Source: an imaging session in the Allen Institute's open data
# Almost within reach: two motor cortex neurons that fire as a water spout draws near

A mouse is waiting for a water spout that creeps toward its mouth. For most of the journey, two neurons in its motor cortex stay quiet. About a millimetre from the goal one of them ignites, and if the spout then lingers, the second joins in. When water comes, both fade. When time runs out with the spout just short, the second cell is still active four seconds later, and it often fires again during the next trial.

Neither cell had any control over the spout. That job belonged to a third neuron, which the mouse was supposed to learn to activate and, in this session, did not measurably learn to. The failure was useful. A spout that lingers, stalls and sometimes stops just short pulls apart things that normally arrive together: nearness, licking and reward.

## The circuit and the experiment

Layer 2/3 of motor cortex lies between incoming signals about the body and the deeper neurons that send commands out of the cortex. Other work shows that motor cortex is strongly driven by sensation from the moving limb (Voigt and colleagues, PLoS Biology, 2026), and that it distinguishes successful from failed actions (Viaro and colleagues, Cerebral Cortex, 2025).

Here, 26 hand-picked excitatory neurons were imaged 125 µm deep in the primary motor cortex of a five-month-old male mouse, about 19 times a second for 27 minutes. They expressed the slow calcium indicator GCaMP6s. Activity is given as ΔF/F, the change in brightness relative to rest, so that 1 means roughly a doubling. The signal shared by 13 weakly active cells serves as a measure of background glow from the surrounding tissue.

One cell, the conditioned neuron, was coupled to the spout. Each trial began with the spout withdrawing and a tone. Whenever the cell's brightness exceeded a threshold, the spout advanced in steps of about 0.7 mm, faster for brighter signals. Nine steps within ten seconds brought it to the place where a lick released water. The mouse succeeded on 39 of 112 completed trials. Mice usually improve at this task within minutes, with the conditioned neuron's response roughly doubling over 40 trials (Daie and colleagues, bioRxiv preprint, 2026).

Two things were unusual. The spout also took a "free" step at the start of most trials, and about every three seconds when the neuron stayed below threshold. And every trial was followed by a pulse of blue light, typically 2.3 s long, which interrupted imaging for that time and about a second more. The records call it photostimulation but do not say what it acted on, or what had been injected into the brain six weeks earlier.

## 1. Two neurons ignite in the last millimetre

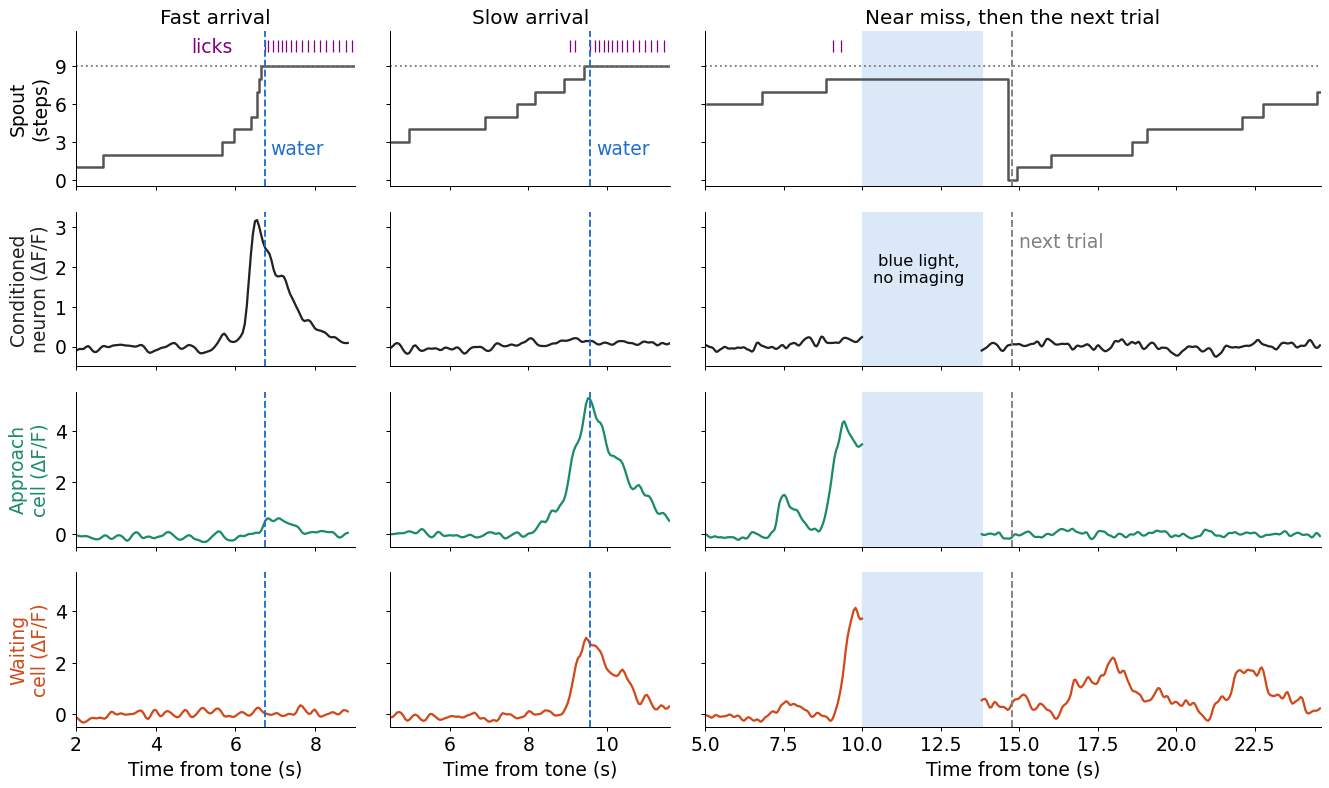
The figure shows three ways a trial could end, chosen as clear examples. I call the two bystander neurons the approach cell and the waiting cell, as descriptions of their behaviour and not as cell types.

Over the first six steps, both averaged a ΔF/F below 0.01. After the seventh step, 1.2 mm short of the goal, the approach cell averaged 0.68. After the eighth, 0.5 mm short, it averaged 2.4 and the waiting cell 1.7. The background reached only 0.10. Elapsed time does not explain the jump, because it was just as steep within the last three seconds of the ten allowed. When the spout paused for half a second or more, the approach cell ignited in 12 of 16 pauses at the seventh step, more strongly after a quick approach, and in 1 of 25 at the sixth.

The two cells came on in order. On rewarded trials the approach cell passed a ΔF/F of 1 a median of 0.21 s after the seventh step, by which time the eighth had often followed. It did so before the tongue first touched the spout on 33 of the 35 trials with a clear response. When both cells responded, the waiting cell came second on 16 of 17 trials, typically by 0.3 s.

Water was not needed. On seven near misses, the spout stopped at the eighth step or took the ninth too late. Each cell exceeded a ΔF/F of 1 at the end of six of these. The approach cell did so on only 1 of 11 misses that stopped at the seventh step, mostly reached in the last half second, and on 1 of 55 with fewer steps. The waiting cell did so on none of those.

The boundary lies close to the reach of the animal, since the tongue never touched the spout before the eighth step. The likeliest mechanism is that the mouse senses the spout entering its range and starts to reach for it, and that these cells belong to that action or receive its sensory consequences. Only contacts were recorded, so licks into the air and movements of the paws went unseen.

## 2. The waiting cell grows with the wait and fades once water flows

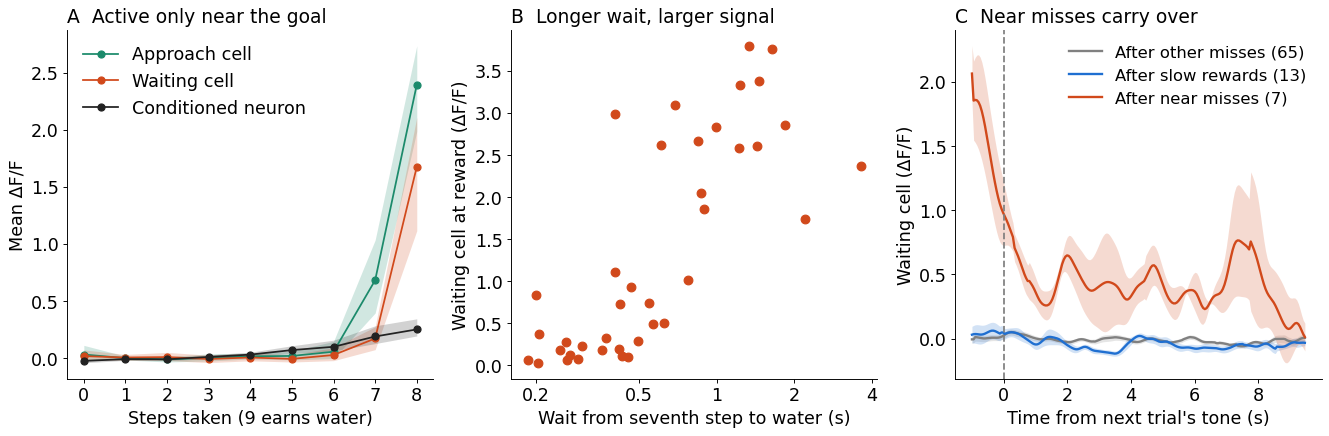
Panel A shows the steep dependence on position, and panel B shows what happened at reward. The time from the seventh step to water ranged from 0.19 to 3.6 s. On the fastest third of rewarded trials, with waits of about 0.4 s or less, the waiting cell barely responded, with a median ΔF/F of 0.18 at reward. On the slowest third, with waits of about 0.85 s or more, it reached 2.7. The rank correlation with waiting time was 0.78, a value never reached in 5,000 shuffles, and it held separately in alternate trials (0.66 and 0.76). The signal levelled off for waits beyond a second or so, and on the longest waits it could peak before the water arrived.

The drinking that followed was the same either way, about 15 licks in two seconds. The waiting cell therefore does not report water or rhythmic licking as such. Nor does it need the tongue to touch a dry spout: the relationship remained (0.67) on the 24 trials in which the very first contact was rewarded.

The approach cell depended less on the wait, giving 1.8 on fast arrivals and 3.6 on slow ones. On average, both cells peaked within 0.15 s of reward and had fallen by half 0.8 to 1.0 s after it, while the mouse was still licking. Given the slow indicator, most of their firing probably ended around the time drinking began.

This produced an odd seesaw. Strong bursts in the conditioned neuron swept the spout through the last millimetre, so the stronger that cell, the weaker the waiting cell (correlation −0.63). It could be mistaken for inhibition between the two. But the link disappeared once waiting time was accounted for, whereas the effect of waiting survived the reverse test (0.62). The two neurons were most likely connected through the apparatus.

The simplest mechanism is a steady drive that lasts while the goal is close but unattained, with the indicator adding up the spikes. No internal timer is required.

## 3. A near miss leaves a trace that lasts into the next trial

Panel C of the same figure shows the most surprising result. After a trial ended, the spout stayed where it was until the next one began. When imaging resumed, about four seconds after a near miss, the waiting cell had a median ΔF/F of 1.6, against roughly zero after other trials. It exceeded 0.3 after all 7 near misses, after 5 of 65 other misses and after 3 of 39 rewards. Four of those five other misses had stopped at the seventh step, the next closest position. The approach cell, by contrast, had returned almost to rest (0.05), and the background was flat.

Up to that point the cell could simply have been responding to a spout that was still tantalisingly close. But its activity outlasted the spout's withdrawal. Five of the following trials ran long enough to examine, and in four of them the cell produced fresh calcium events while the spout was far away. From two seconds after the tone onward, it produced 7 events above a ΔF/F of 0.5 in 32 s of such time. In all other trials together it produced 5 in 668 s. These were new rises, which the slow decay of the indicator cannot create.

Strong firing alone was not enough to cause this. Slow rewarded trials drove the cell hard too, yet left nothing behind. Between three and ten seconds into the next trial, its median level was 0.26 after near misses and −0.04 after slow rewards (p < 0.001).

The cell thus behaves as though a nearly successful attempt opens a state that water closes. Outcome signals that reach the next trial have been described in deeper neurons of mouse motor cortex (Levy and colleagues, Neuron, 2020, as summarised by Viaro and colleagues). Here the trace was selective for almost succeeding, since ordinary failures left essentially none.

My guess is that the mouse stays poised to reach, or keeps making small attempts, and that the cell follows this state. The mouse licked the dry spout on five of the seven near misses, and on no other miss. A memory held within the cortex would look the same without movement recordings. This is one neuron and seven near misses, noticed while exploring the data, and it needs repeating.

## 4. Rare, solitary bursts won the rewards but did not become more common

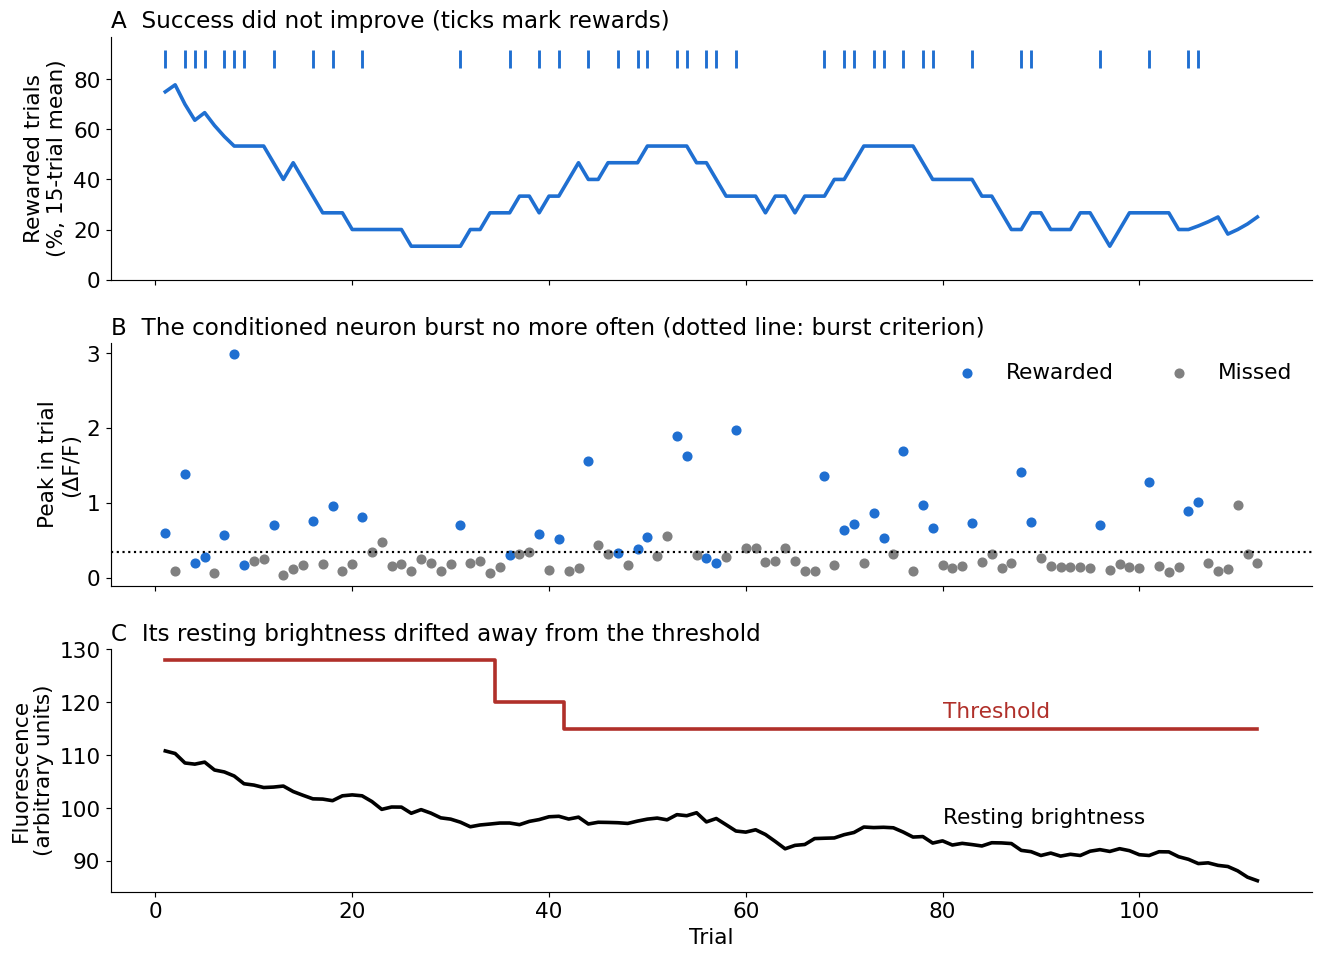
The conditioned neuron spent most of the session near rest. During trials it burst about 2.7 times a minute, counting rises above a ΔF/F of 0.35, and its median burst reached 0.65. These events largely settled the outcome, as the task intends. Of 39 trials with a burst, 32 were rewarded, compared with 7 of 73 without one. Even without a burst, free steps and small threshold crossings typically carried the spout five steps.

The bursts were not part of a wave across the recorded population. At the start of 39 bursts that began with the spout still distant, none of the other 25 cells changed reliably, and neither did the background. With the spout distant, those cells together predicted only 7% of the conditioned neuron's fluctuations on held-out trials. Its drive presumably came from inputs outside this small sample.

There was no sign that the mouse gained command of those inputs. Bursts occurred on 19 trials in the first half of the session and 20 in the second. Their rate went from 2.5 to 3.0 a minute, a ratio whose uncertainty spans 0.65 to 2.1, so even a near doubling could have been missed. The cell had no reliable response to the start of a trial beyond the background. Success across the four quarters was 39%, 39%, 39% and 21%.

The mouse had not lost interest in water: it licked about 15 times in the two seconds after a reward in every quarter. Nor was the whole circuit static. One other bystander's response at reward grew from 0.10 to 0.41 between the two halves, though nothing depended on it.

It is tempting to blame the blue light for the absence of learning. With light on every trial and no comparison session, that remains a guess. Scarce bursts, and a spout that often moved regardless of the neuron, would also make it hard for the brain to discover which activity deserved credit.

## 5. The neuron's fading brightness changed the difficulty

The threshold was a fixed brightness, but the conditioned neuron dimmed from about 111 to 86 units, as the bottom panel above shows. Most other cells dimmed too, by a median of 14% between the first and last few minutes. Bleaching of the indicator or a slow optical change is the probable cause.

The same burst therefore bought less movement as time passed. The mouse won 7 of its first 10 trials, then only 5 of the next 24, when the free steps also slowed from 2.3 to 3.1 s apart. After the threshold had been lowered twice, it won 17 of 39. As the cell dimmed further, it won 7 of the last 32.

Success was 54% on the third of trials with the smallest gap between resting brightness and threshold, and 22% on the third with the largest (p = 0.02 against time-shifted controls). But twice as many small-gap trials contained a burst (18 against 9), which could explain over half of that difference. Fading shows more cleanly on trials with no burst, where the spout averaged 6.8 steps with a small gap and 4.7 with a large one. What looks like a slump, a recovery and a second slump was probably partly optical.

## 6. Other neurons report the spout's movement

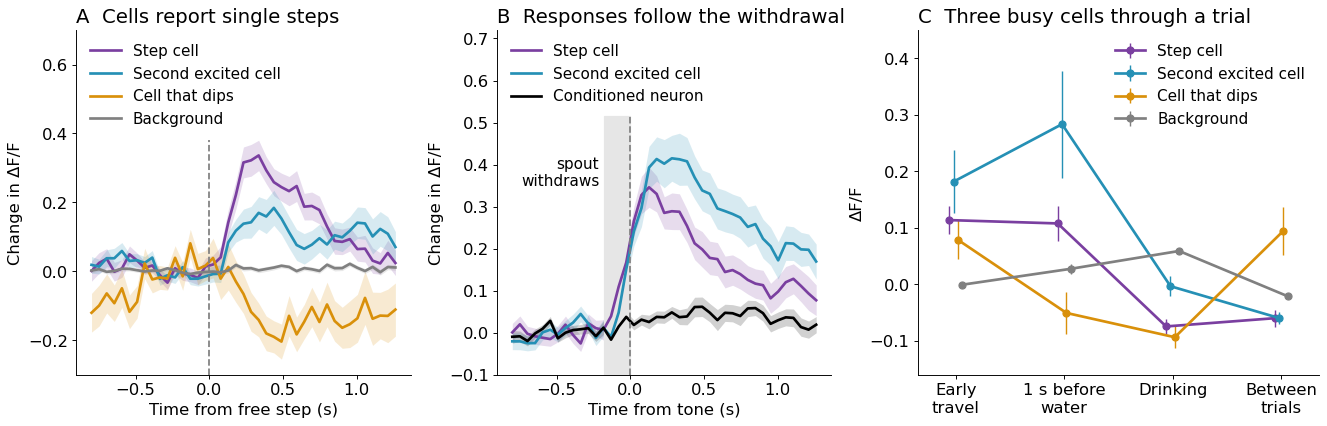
Free steps are a natural experiment, because they moved the spout without any command from the conditioned neuron. At least four of the 26 cells responded reliably within a second of 107 isolated free steps, compared with similar quiet moments without a step. Most were excited, but some dipped. The clearest, the step cell, rose by about 0.3 and reached half of that in 0.13 s. The background hardly changed, and the brain's average sideways shift was under a micrometre.

After a pause of two seconds or more, the step cell responded about equally to free steps and to steps triggered by a threshold crossing (0.21 and 0.19). That does not reveal how it treats self-generated movement. The crossings behind isolated steps were mostly flickers lasting a tenth of a second, too brief for this indicator and probably measurement noise.

Sensitivity to the spout probably explains most of the apparent response to the tone. Cells that responded more to steps also responded more at the start of a trial (rank correlation 0.63 across cells). Two of the strongest responders were already halfway up when the tone began, as panel B shows. The spout had started to withdraw 0.18 s earlier, and measured from that moment their delay was 0.14 to 0.16 s, close to their delay after a step.

News of the spout thus reached this circuit quickly, whether through touch, sound or a small reflex movement. It had little effect on the conditioned neuron. That cell rose by about 0.03 after free steps, about a twentieth of a typical burst. The spout's movement is unlikely to have done much to sustain itself by exciting its own controller.

## 7. In a sparse population, the busiest cells follow the spout

The median cell produced 2.6 detectable calcium events a minute, with a range of 0.25 to 9.7, and stood clearly above its noise 2.4% of the time. The typical pair was only weakly correlated (0.10), and not at all once the background was removed. Single spikes were probably missed, and the cells were chosen by hand, so these figures describe this sample only.

Around reward, 20 of the 26 cells brightened significantly. Most of these rises were about the size of the background's, near 0.1, and may be light from surrounding axons and dendrites. The approach cell, the waiting cell and the conditioned neuron stood far above it.

Three of the busiest cells went the other way, as panel C shows. One to two seconds into drinking they were 0.17 to 0.19 below their level during the spout's early travel, even though the background was raised. Yet drinking need not be the cause. The step cell and a second cell excited by steps were about as quiet between trials, when the spout stood still and the mouse was not licking it. The third dipped after steps, and had made most of its fall a second before the water came. The spout's movement, and its ending, probably explain most of the drop.

## What the session suggests

In this one mouse, neurons in one patch of cortex divided the approach of a reward among themselves. Some reported each movement of the spout, one marked its arrival near the mouth, and one grew active when it lingered there without giving water and remained so after the chance was lost. The circuit carried clear information about the spout's movement and nearness, yet the one neuron that could have improved matters showed no detectable change. Whether these signals are sensations, attempted movements or evaluations cannot be settled without seeing the animal's face and paws. They do show that a response at the moment of reward can be largely a record of the wait that preceded it.

